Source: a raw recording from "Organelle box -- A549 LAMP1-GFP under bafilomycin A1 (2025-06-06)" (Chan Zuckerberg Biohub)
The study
Live A549 human lung adenocarcinoma cells, endogenously GFP-tagged at LAMP1 (a marker for lysosomes), were given bafilomycin A1 (5 or 50 nM), which blocks lysosomal acidification, or the vehicle DMSO, either about 3 h or about 20 h before imaging, and filmed four times on a spinning-disk confocal.

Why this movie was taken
It is one of nine fields of well 04, a vehicle control: uninfected cells given DMSO 3 h before the first frame, without bafilomycin. Four panels show one field: top left, LAMP1-GFP; top right, brightfield, one plane; bottom left, nuclear stain; bottom right, GFP (green) merged with the nuclear stain (magenta). There are only 4 frames, at 3, 4.65, 5.65 and 6.65 h after treatment, at 0.349 µm per pixel, so cells can move, divide or detach unseen between frames. GFP is a maximum projection that may not span the cells' whole depth. Fluorescence is shown with fixed contrast and gamma 0.7, and the brightest parts can saturate. Bleaching, drift and focus were not corrected. Fields of one well may overlap. The recording was not chosen for what it shows.

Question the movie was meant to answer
In vehicle-treated cells, what are the brightness, size and distribution of the LAMP1-GFP signal, and do they, the nuclei or the cells' shapes change between 3 and 6.65 h after treatment?

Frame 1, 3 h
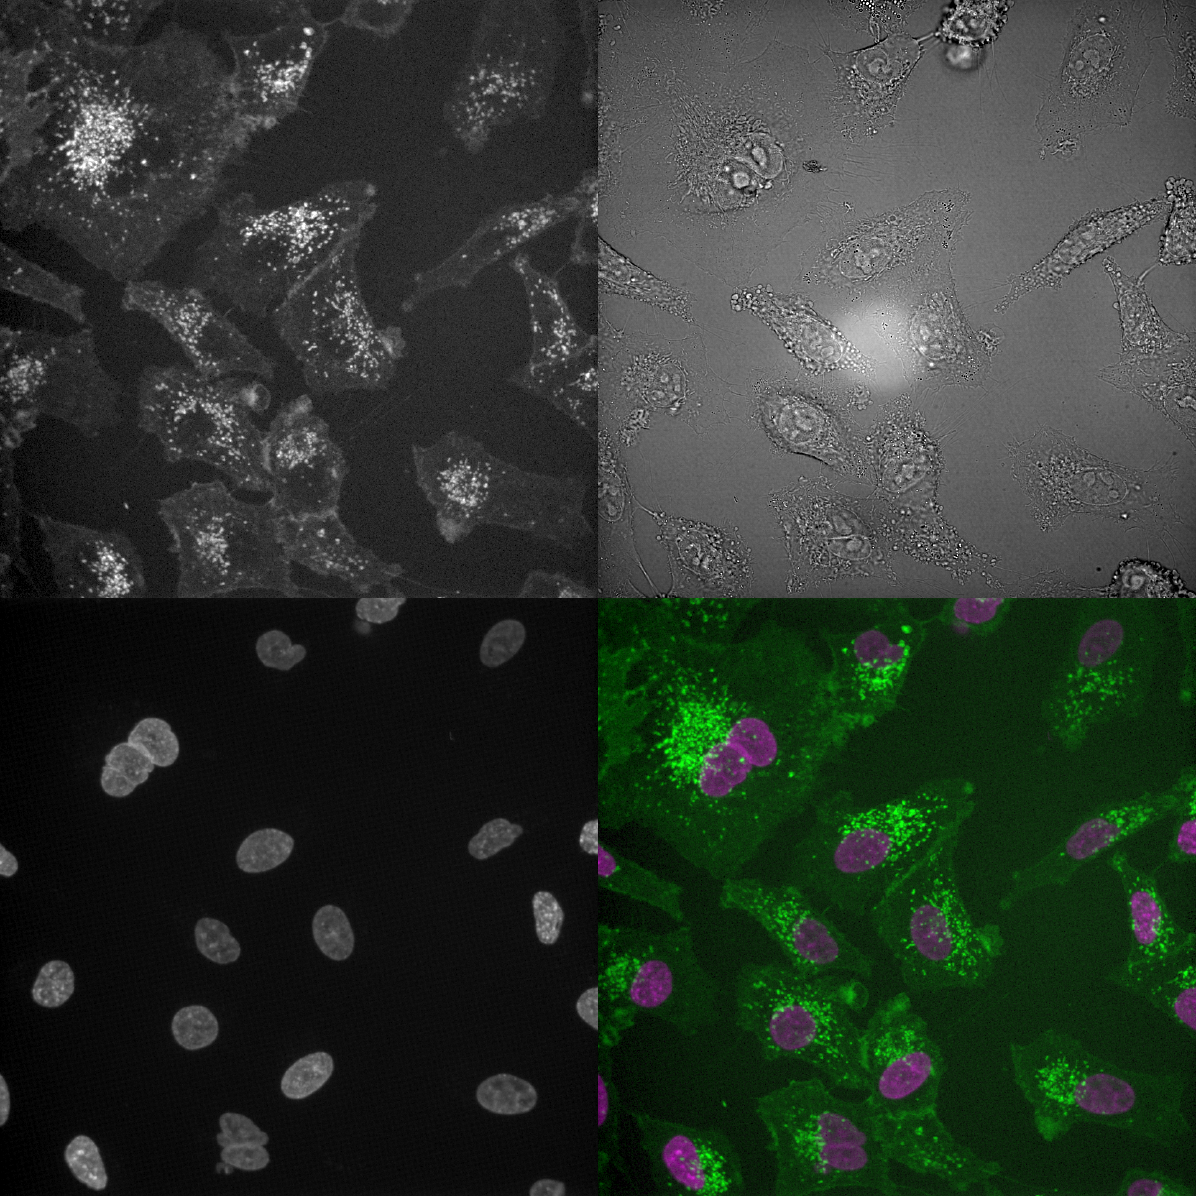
These A549 lung adenocarcinoma cells digest material from endocytosis and autophagy in lysosomes, which V-ATPase pumps keep acidic so that their hydrolases work. LAMP1 is a heavily glycosylated protein of the limiting membrane of lysosomes and late endosomes, so the GFP on the endogenous protein reports where these compartments are and how much LAMP1 they hold, not their pH. Bafilomycin blocks the pump; this well received only DMSO, so it shows how far lysosomes, nuclei and cell shape vary without that block.

At 3 h LAMP1 sits in many small, separate puncta, densest beside the nucleus and sparser toward the edges. In other cells, dynein draws lysosomes along microtubules toward the centrosome while kinesins carry them outward (PMC9452499), and that balance probably sets this pattern. The fainter LAMP1 haze that outlines the cells may be protein at the plasma membrane, plus small unresolved carriers.

Most cells are well spread or elongated, with oval nuclei and no clear mitotic chromosomes. They already differ, though. The spindle cell, the long cell to its right and a compact cell at the top carry many bead-like surface blebs, probably where actomyosin pressure lifts the membrane off its cortex. One very large cell holds adjoining, lobed nuclei and the biggest lysosome cluster, perhaps after failed cytokinesis. A bright, refractile body with blurred DNA stain, probably remains of a dead cell, lies against the compact top cell.

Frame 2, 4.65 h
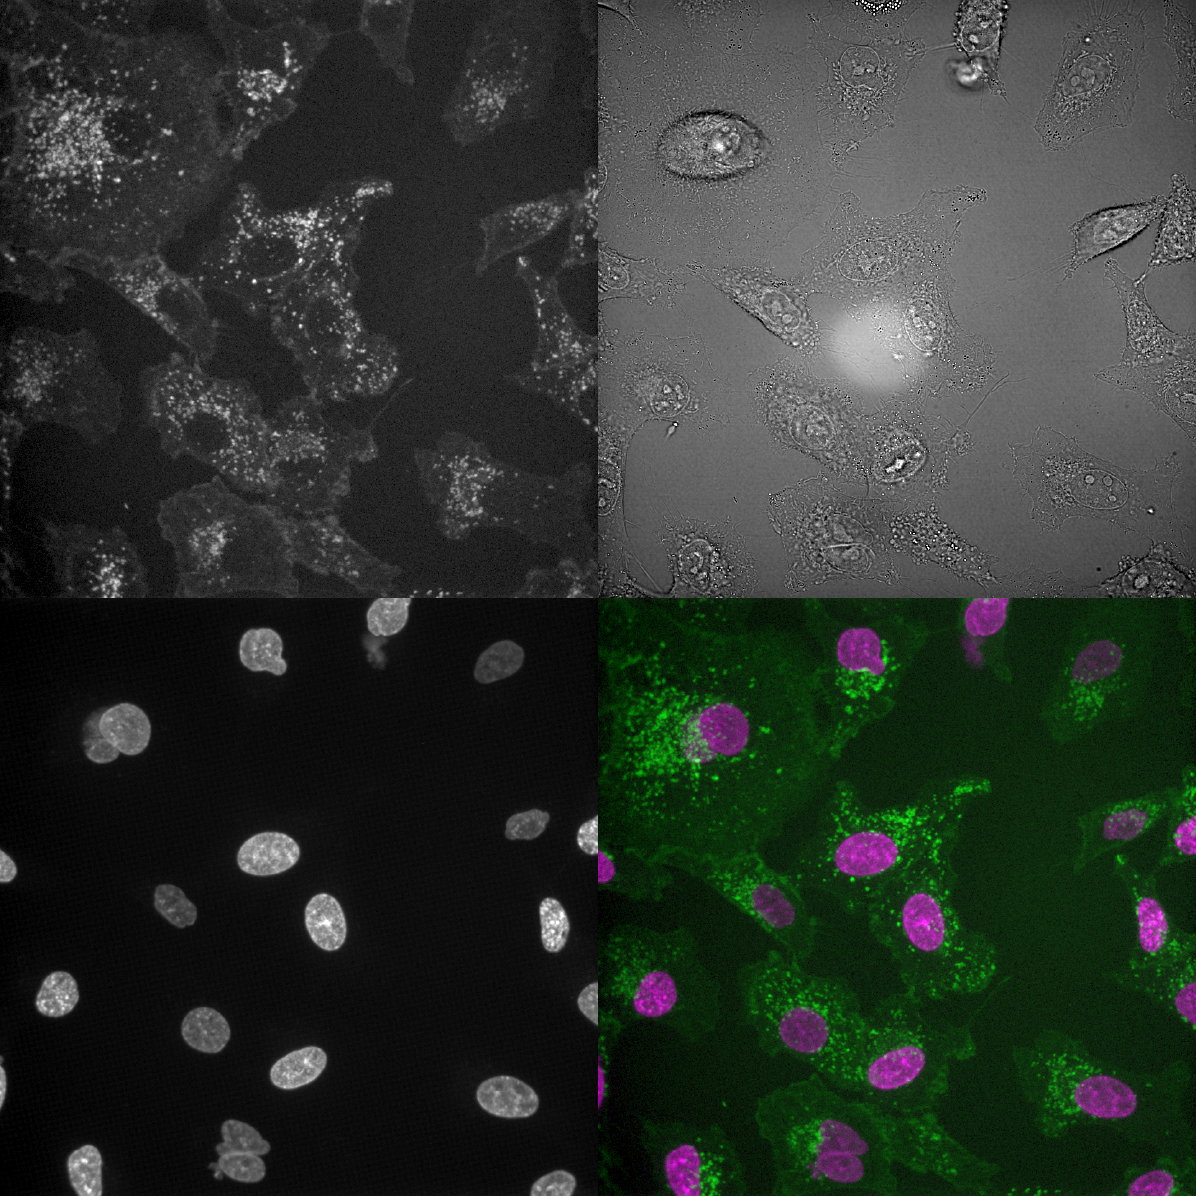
The cells crawl and remodel while their lysosomes keep their punctate form. The spindle cell's nucleus has travelled about 19 µm and the others 1 to 12 µm. Most of the blebs on the spindle cell, the long cell to its right and the compact top cell have gone, so their cortex has probably settled or been rebuilt; the granular cell at the bottom stays beaded. The central cell has extended a second arm, its older broad lamella has narrowed to another, and puncta line both, packed most densely at the older arm's tip. The long cell has lost its tail and is now short, leaving thin fibres where the tail had been. This is probably ordinary actomyosin-driven migration, with microtubule motors repositioning lysosomes.

In the giant cell the dense cluster has loosened and its nuclei now overlap, one partly out of focus. Its centre also looks domed in brightfield, so it has probably thickened there, although a focus change could contribute.

LAMP1 puncta are about 13% dimmer overall, and the cell-free background dims too, so bleaching or a change in imaging could explain this without protein loss. Many nuclei stain more brightly, some about threefold and others hardly, but most keep their size and show no mitotic condensation; continued dye uptake, differing between cells, is likelier than DNA gain.

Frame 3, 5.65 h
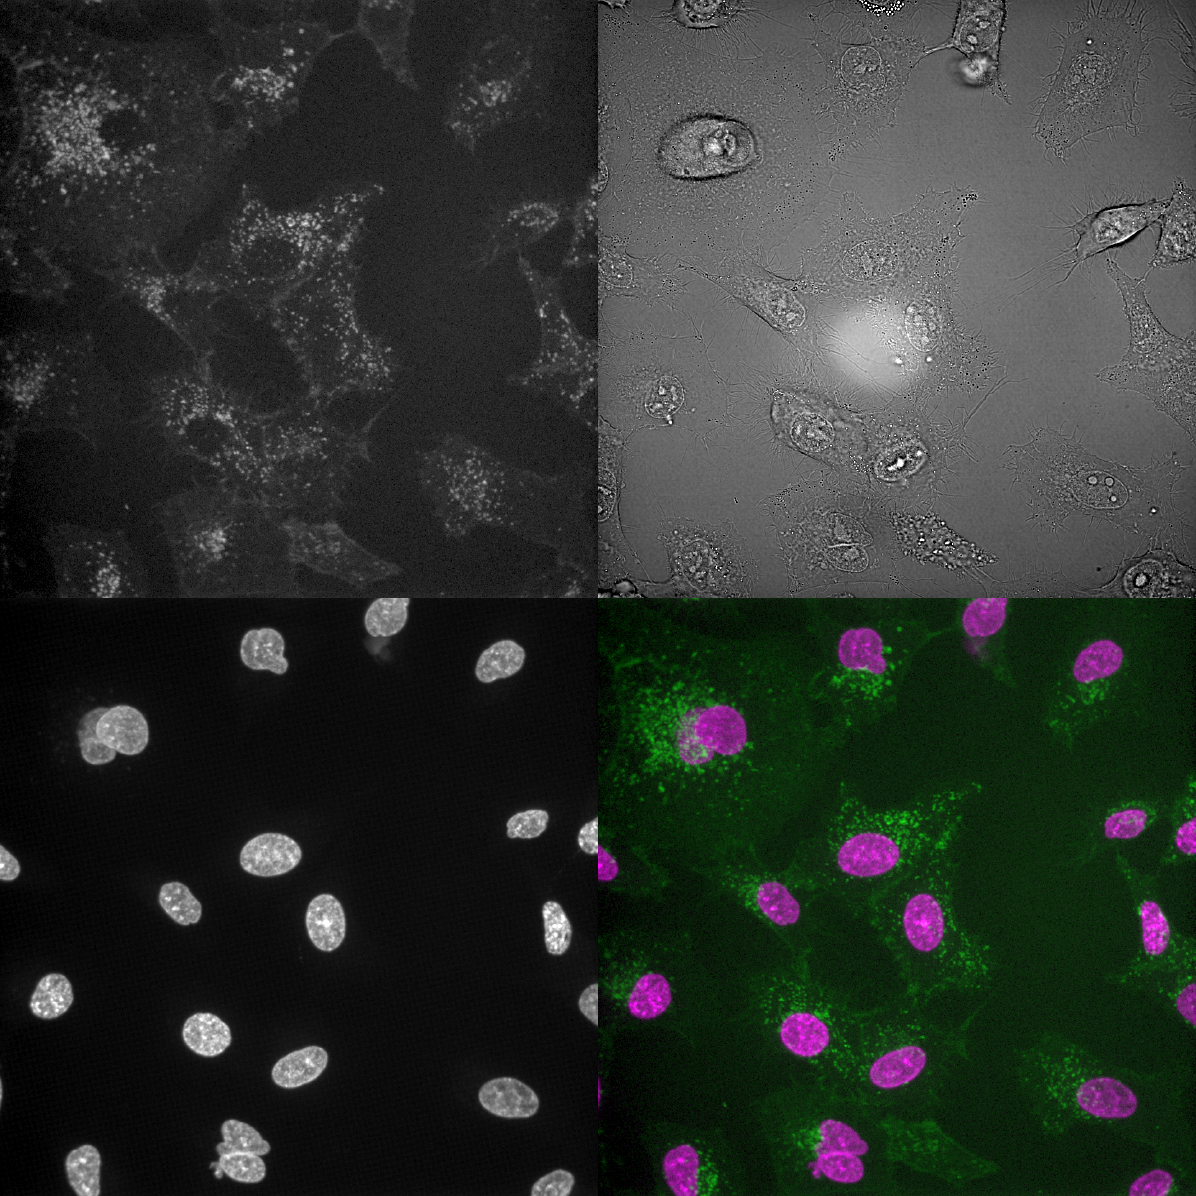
Many cells are now pulling in their margins while their nuclei almost stand still, typically moving well under 1 µm in the hour. Fine threads, probably retraction fibres still anchored to the substrate, trail from the upper-right cell, the compact cell at the right and several cells at the left and bottom. The spindle cell beside the central pair has narrowed, and the round-nucleus cell below it has drawn in to a sharper outline. Actomyosin contraction with loss of adhesions would explain this. With no bafilomycin here, light or dye stress, DMSO or ordinary motility are candidates; in fibroblasts, fluorescence light alone disturbs contractile force before shape changes follow (PMC4686977).

The lysosomes stay separate and mostly juxtanuclear. LAMP1 is clearly dimmer across the field, but the typical punctum keeps its width of about 1 µm, close to what this image can resolve, so the lysosomes need not have shrunk. Both arms of the central cell have thinned. The dense puncta at the older arm's tip are largely gone, and both arms lose more signal than the cell body, so some lysosomes have probably moved back toward the nucleus. The dimming elsewhere is so widespread that it fits bleaching or an imaging change better than LAMP1 degradation, though some loss is possible.

The formerly dim nuclei have largely caught up with their neighbours, supporting uneven dye uptake; none shows mitotic or apoptotic condensation.

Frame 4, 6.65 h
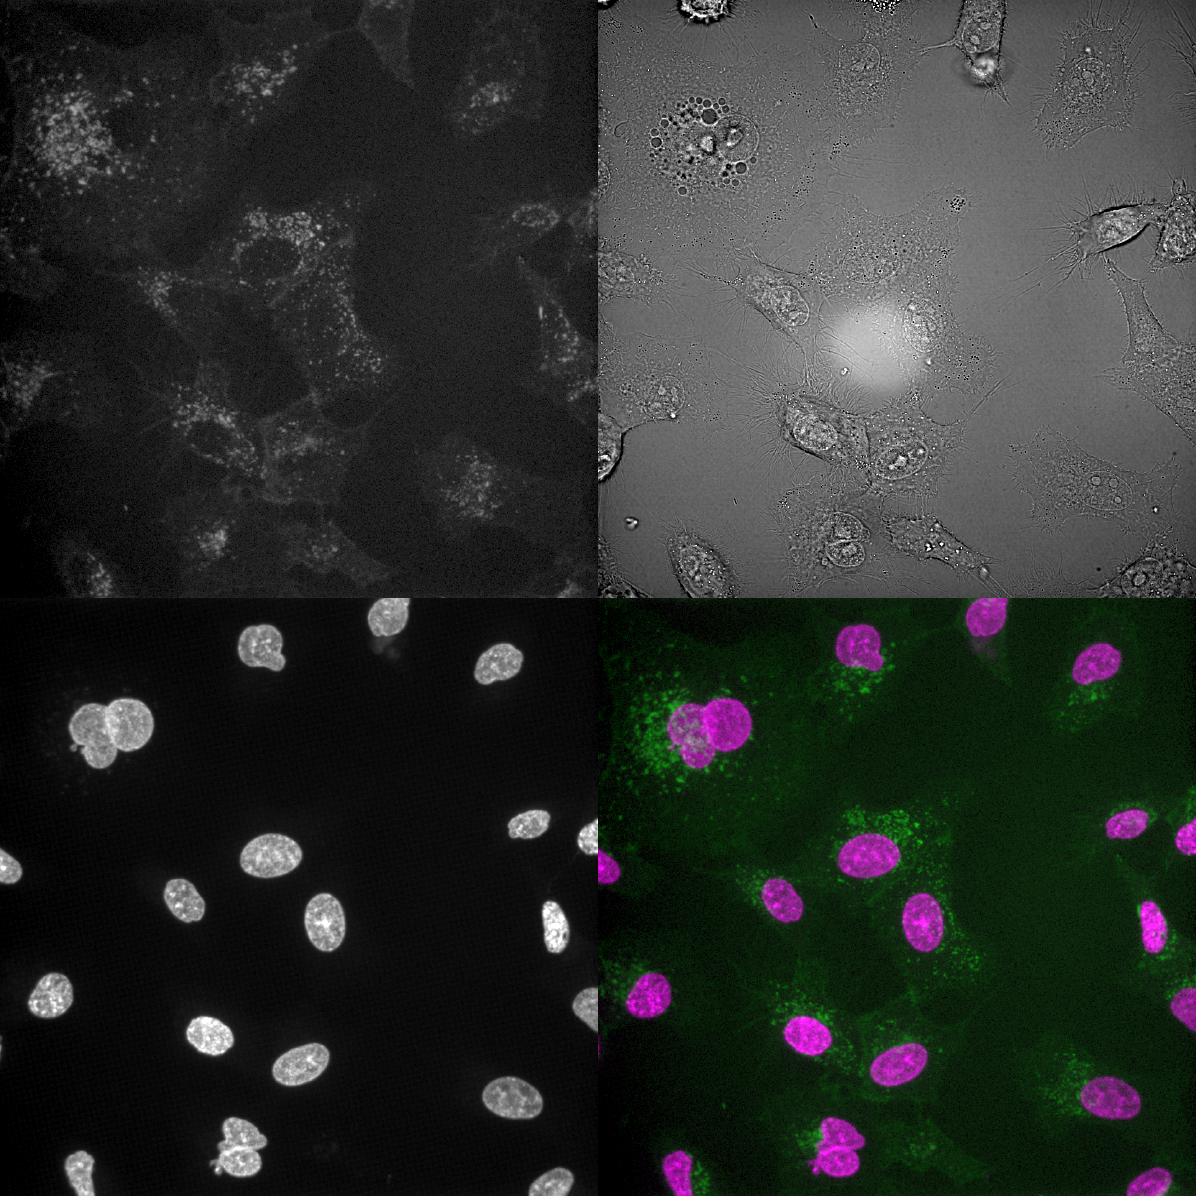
The giant multinucleate cell changes most: its domed centre has flattened, and brightfield now shows many round vacuoles around the nuclei, roughly 2 to 5 µm across. They look dark where the dense nucleoli look bright, as watery contents would, although focus also affects this. Its nuclei, stacked before, lie side by side in focus, with small nuclear fragments beside them, so the cell probably relaxed and spread there. The vacuoles may have swollen within the hour or been hidden by the refractive dome. LAMP1 forms no rings around the larger ones and stays in a punctate cluster to one side, so macropinosomes or dilated ER are as plausible as swollen endolysosomes. Because this cell had no bafilomycin, vacuoles alone cannot be taken as a drug effect.

Elsewhere contraction continues unevenly. The round-nucleus cell has narrowed, bristles with retraction fibres and has a smaller, more oval nucleus. The cell in the lower-left corner and one at the left edge, both flatter an hour ago, have drawn into compact, sharp-edged bodies, while others stay spread. Nuclei still move only about 1 µm.

LAMP1 dims again, to about half its puncta signal at 3 h, but keeps its juxtanuclear pattern. Nuclei remain sharp and bright, favouring GFP bleaching over general defocus, though protein loss is not excluded. No nucleus shows mitotic condensation.

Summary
Lysosomes receive material from endocytosis and autophagy, and V-ATPase acidifies them so that their hydrolases can digest it. LAMP1 marks their limiting membrane. In other cells, microtubule motors balance their position between cell centre and edge (PMC9452499). In this vehicle well, LAMP1 puncta were small, separate and mostly juxtanuclear at 3 h, and several cells were blebbing. By 4.65 h most of those blebs had gone and cells had moved: the central cell had a second arm, with puncta lining the new arm and packed at the older one's tip; an elongated cell had shortened, and the giant multinucleate cell had domed. At 5.65 h nuclei had almost stopped moving and many margins had drawn in, leaving probable retraction fibres, while the central cell's arms thinned and the older one lost its dense tip puncta. At 6.65 h the giant cell had flattened to show many large vacuoles, and further cells at the left contracted. LAMP1-GFP dimmed throughout, as nuclear stain rose and then largely levelled off. Bleaching and continued dye uptake are the likeliest causes. No nucleus in focus showed mitotic chromosomes or apoptotic condensation; a blurred, DNA-stained body against the top cell, present from 3 h, is probably dead-cell remains.

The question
The movie answers this partly. In all four frames LAMP1 puncta stay separate and mostly juxtanuclear, with a typical width of about 1 µm. That is close to the resolution limit, and puncta in a field given 50 nM bafilomycin for 3 h have almost the same width, so the lack of visible swelling does not by itself distinguish vehicle from drug. Puncta brightness falls at every step, to about 87%, 67% and 54% of its 3 h value. Two other fields of the well and the bafilomycin field fade by at least as much, and cell-free background fades too, so the fall cannot be read as LAMP1 loss. Most nuclei keep their size and outline while staining brighter, though the round one becomes smaller and more oval. Cell shape changes most, by migration and bleb loss at 4.65 h, retraction at 5.65 h, and vacuolation of one cell with further contraction at 6.65 h. One field cannot represent all vehicle-treated cells.

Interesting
First, the giant cell shows large vacuoles at 6.65 h without bafilomycin, and another field of this well shows similar ones then. They could be macropinosomes, dilated ER or swollen endolysosomes with little LAMP1; in the giant cell they could also have been hidden by the earlier dome. Their presence is clear, but their identity is not. Dextran uptake, ER and Rab markers, and z-stacks would separate these.

Second, nuclei move about 2.4 µm/h between 3 and 4.65 h, then only 0.6 and 1.1 µm/h while fibres appear. Two other fields of the well slow as well. Migration may have stalled through light or dye stress: strong blue light slows prostate cancer cells (PMC8718804), although the light dose here is unknown. In a field given DMSO for 20 h, many cells round up and bleb, with shrunken nuclei, in the later frames, so vehicle cells can be harmed without bafilomycin. Ordinary pausing, medium or DMSO remain possible, so confidence is moderate. Tracking many cells with lower light, without dye and without DMSO would test it.

Third, a cell near the bottom keeps a lobed or double nucleus with small fragments in every frame, already present at 3 h, and the giant cell shows similar fragments at 6.65 h. These are probably micronuclei from earlier faulty division rather than apoptosis, since the cells persist. Lamin and centromere staining, with long division tracking, would test this.

